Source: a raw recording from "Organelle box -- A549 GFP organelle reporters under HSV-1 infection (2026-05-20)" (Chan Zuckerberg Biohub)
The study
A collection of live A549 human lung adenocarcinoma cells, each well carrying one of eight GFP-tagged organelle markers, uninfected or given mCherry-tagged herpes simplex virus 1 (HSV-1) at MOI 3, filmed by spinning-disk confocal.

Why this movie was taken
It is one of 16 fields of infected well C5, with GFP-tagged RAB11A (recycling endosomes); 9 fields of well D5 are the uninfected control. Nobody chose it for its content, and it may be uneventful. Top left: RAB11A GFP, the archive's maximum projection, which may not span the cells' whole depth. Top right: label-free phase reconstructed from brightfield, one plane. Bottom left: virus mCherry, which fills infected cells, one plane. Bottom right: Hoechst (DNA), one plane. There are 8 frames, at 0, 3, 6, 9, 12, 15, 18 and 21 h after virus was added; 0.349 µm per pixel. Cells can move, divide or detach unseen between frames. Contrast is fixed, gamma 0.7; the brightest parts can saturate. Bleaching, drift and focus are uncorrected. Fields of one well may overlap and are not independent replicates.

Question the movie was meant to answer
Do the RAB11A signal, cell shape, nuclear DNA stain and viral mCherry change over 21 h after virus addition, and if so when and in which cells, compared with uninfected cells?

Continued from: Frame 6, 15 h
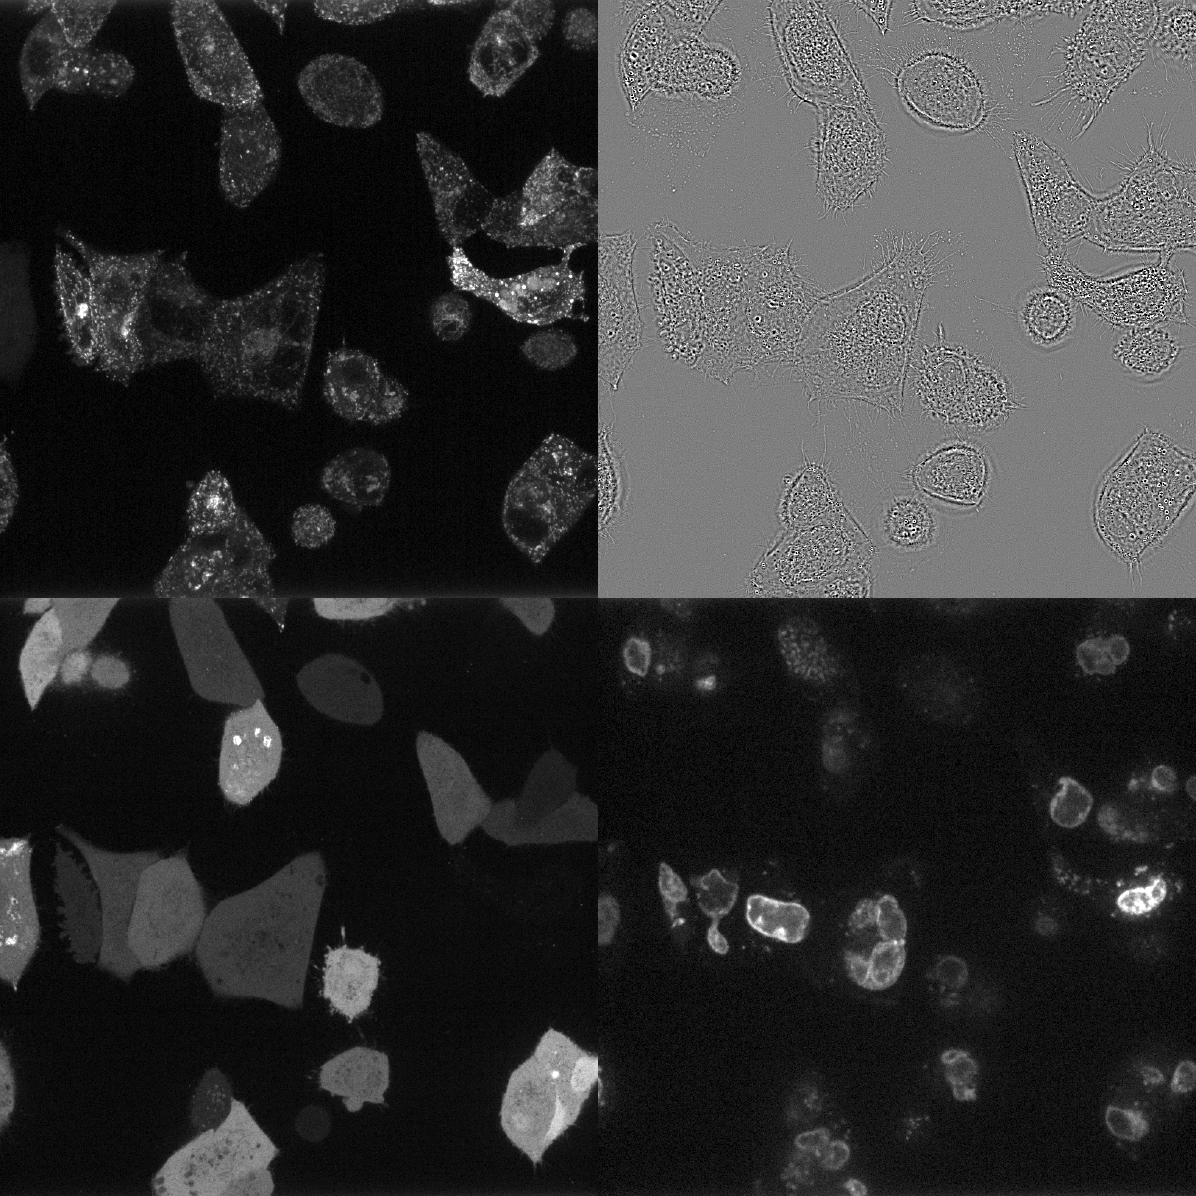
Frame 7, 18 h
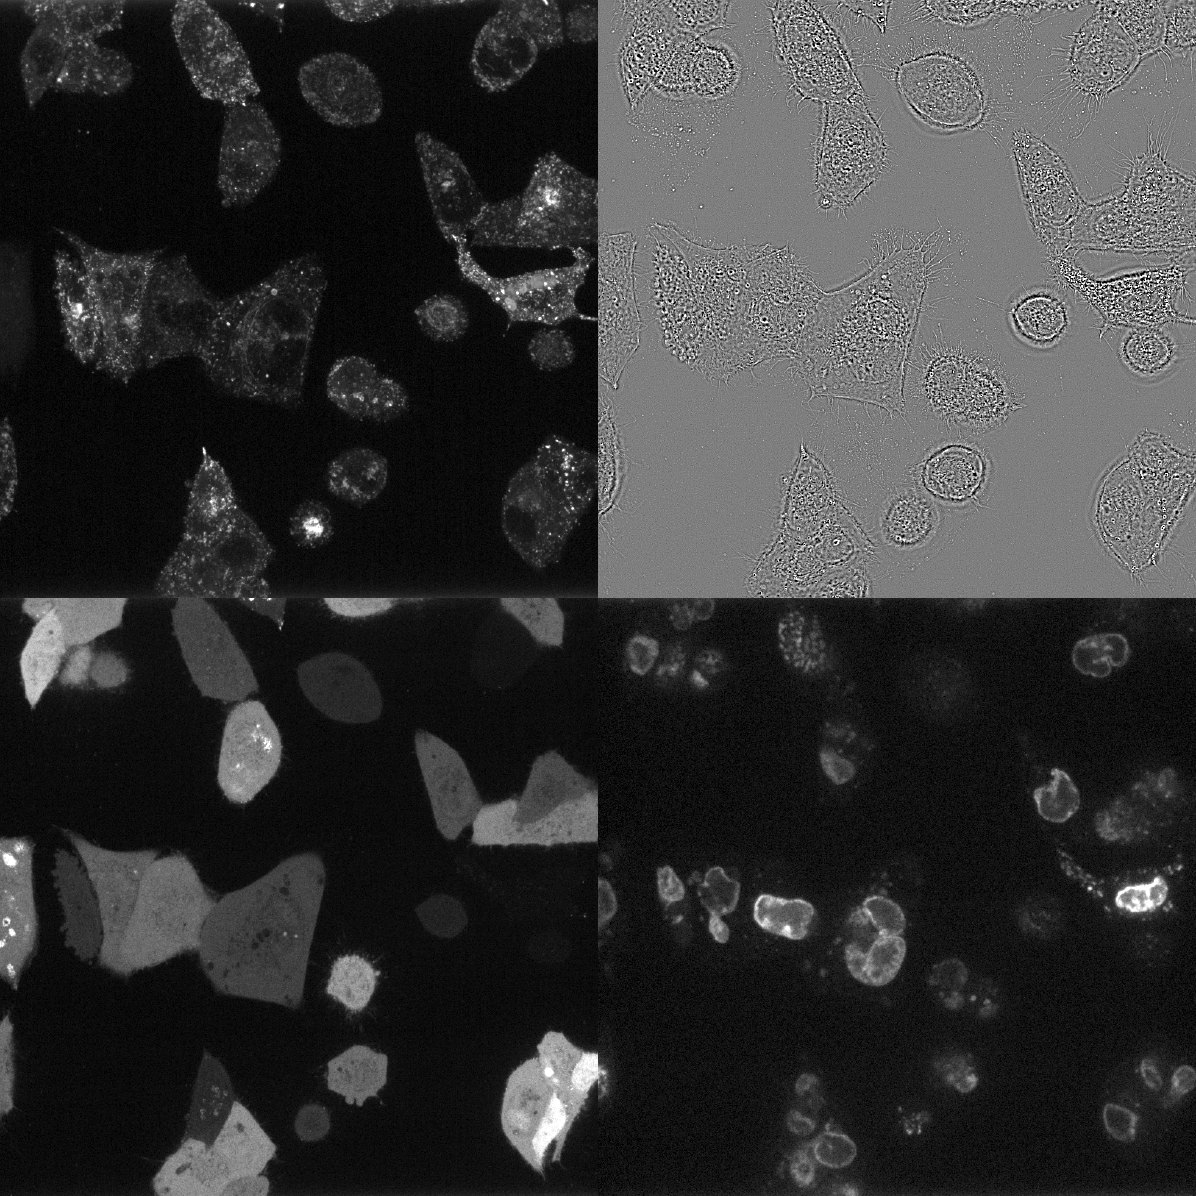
Infection is now reaching cells that had stayed silent, while earlier infections keep progressing. mCherry climbs steeply in the lower cell of the right-edge cluster, appears in the small round cell below it, and is just detectable in the upper-right cell. That cell's nucleus already has a chromatin rim, again suggesting that reporter level can lag behind nuclear stage. The RAB11A-rich right cell still lacks appreciable mCherry, yet its body has narrowed onto thin tails. Its nucleus, always the field's brightest in Hoechst, is about half its 6 h size but no smaller than at 15 h, so the cell is shrunken without clear nuclear collapse. This could be stress, stalled infection or early death.

RAB11A has gathered into one bright cluster in the small lower round cell as its still low mCherry rises several-fold, into a row of bright spots across the doublet, and into juxtanuclear patches in two right-cluster cells. Probably endosomes are being drawn toward the microtubule-organising centre. The left pair keeps one bright cluster while the other has faded.

The formerly isolated cell's large mCherry bodies have given way to finer granules, so the coalescence I proposed is not a steady process. Ring-like bodies in the left-margin cell suggest vesicle-bound reporter. Dark spaces, probably vacuoles, become more prominent in the large central cell.

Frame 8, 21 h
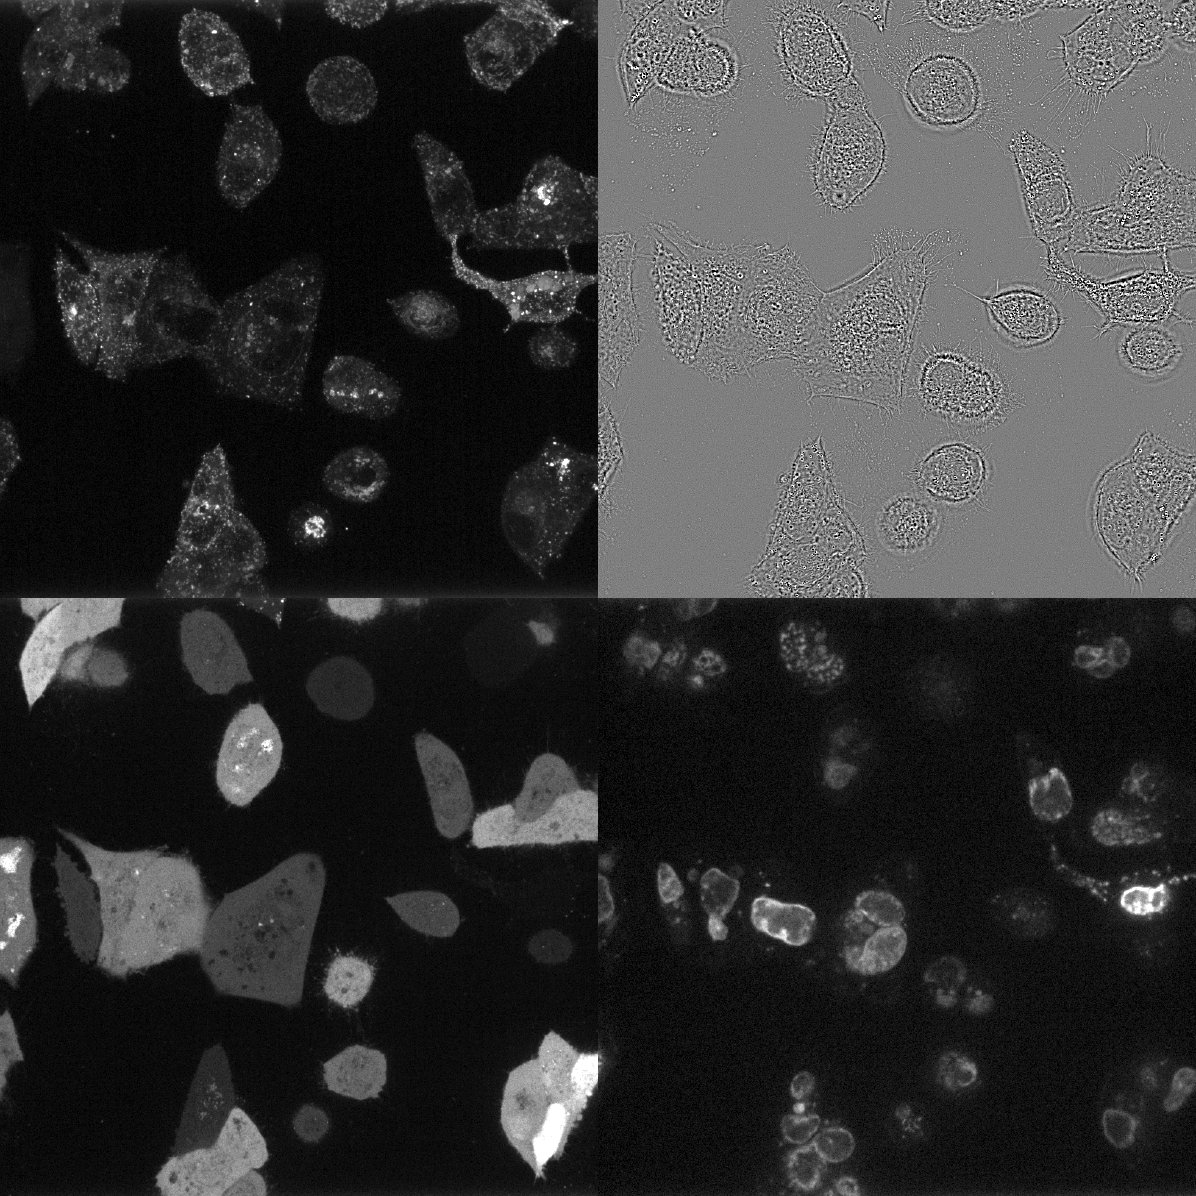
Infection keeps recruiting late cells without yet destroying the culture. mCherry climbs in the small round cell beside the RAB11A-rich right cell as it stretches into a teardrop with a fine process, so its rounding was reversible. mCherry is now clear in the round cell below. The RAB11A-rich cell still lacks appreciable mCherry and narrows further, while its nucleus stays much the same.

The oval cell finally rounds and the elongated upper cell shortens, with little mCherry gain. In the central island the two middle cells now have nearly equal mCherry, but a faint edge still separates them and RAB11A remains brighter in one than the other up to that edge. This argues against fusion: the dimmer cell has probably caught up. Their left neighbour stays dim across a cleft.

RAB11A tightens into a juxtanuclear patch in the right cluster, keeps its row of bright spots in the doublet and stays clustered in the small lower cell, but remains fine in the central cells. Uninfected cells show no such shift towards clustering as they grow to confluence, so the repositioning is probably linked to infection, though it is cell-specific. mCherry clumps have re-formed in the formerly isolated cell and persist in the left-margin cell, suggesting reversible aggregation there. Chromatin rims persist.

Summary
HSV-1 must deliver its genome to the nucleus and express genes before mCherry accumulates, and here cells crossed that threshold at different times. At 0 h spread A549 islands carried fine GFP-RAB11A puncta and no detectable mCherry. Cells retracted by 3 h, essentially without mCherry, and their cover fell from 66% to 41% of the field by 21 h, while uninfected islands spread to confluence. A few cells expressed mCherry by 6 h, cells making up about half the cell area by 9 h, and nearly all by 21 h. By 12 h chromatin in several nuclei had shifted towards bright rims, probably displaced by viral replication compartments, sometimes while mCherry was low. From 15 h some strong expressers rounded, including the triangular cell and one doublet member, but the central cells stayed spread despite rising mCherry. RAB11A, which recycles membrane to the surface, lost average signal and became more clustered overall, but stayed fine in some cells. Most cells remained attached, and no new virions or release can be seen.

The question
Yes, all four readouts change, set against three uninfected fields of one well. mCherry rises cell by cell from 6 h and is absent from uninfected cells. Shape changes from 3 h, before mCherry, and some contractions reverse; uninfected cells instead spread, divide and fill the field, so retraction goes with the inoculum, though infection before reporter expression cannot be separated from other effects of it. Nuclear rims are clearest in the central island at 12–21 h, are commoner in a second field of this well, and are rare in uninfected nuclei; general Hoechst dimming also occurs without virus and is not specific. Mean RAB11A signal per cell area falls about 40% by 21 h, as in two other infected fields, against about 3–13% without virus, and its unevenness rises by half while it falls slightly in uninfected cells. Clustering is obvious in the small lower cell, doublet and right cluster at 18–21 h, yet RAB11A stays fine in the central cells despite rims and mCherry. Rounded cells may extend beyond the projected depth, so the size of the RAB11A loss is uncertain. With one well per condition, a well effect cannot be excluded.

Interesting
1. RAB11A signal declines in infected cells, including the left pair after it has re-spread, so rounding alone does not explain it. It could reflect reduced host protein synthesis, degradation or movement out of the imaged depth. Confidence is moderate for the loss, low for the cause; full-depth stacks with a RAB11A immunoblot over time would test it.

2. The RAB11A-rich right cell never gains appreciable mCherry, yet contracts around a nucleus that halves in section between 6 and 15 h, first denting beside large RAB11A bodies. It was unusual from the start, with the brightest nucleus and Hoechst-positive cytoplasmic granules at 0 h, so neither is a product of infection. The contraction is clear; its cause could be abortive infection, unrelated stress or dying. Staining for ICP4, viral DNA and cleaved caspase-3, with a lysosomal marker for the granules, would separate these.

3. Infected nuclei differ: central ones have rims, while the elongated upper cell's nucleus is coarsely speckled at 15–21 h. This could reflect different replication-compartment layouts, or the optical plane through the nucleus. Confidence is moderate for the difference, low for its meaning; ICP8 staining with Hoechst z-stacks would test it.

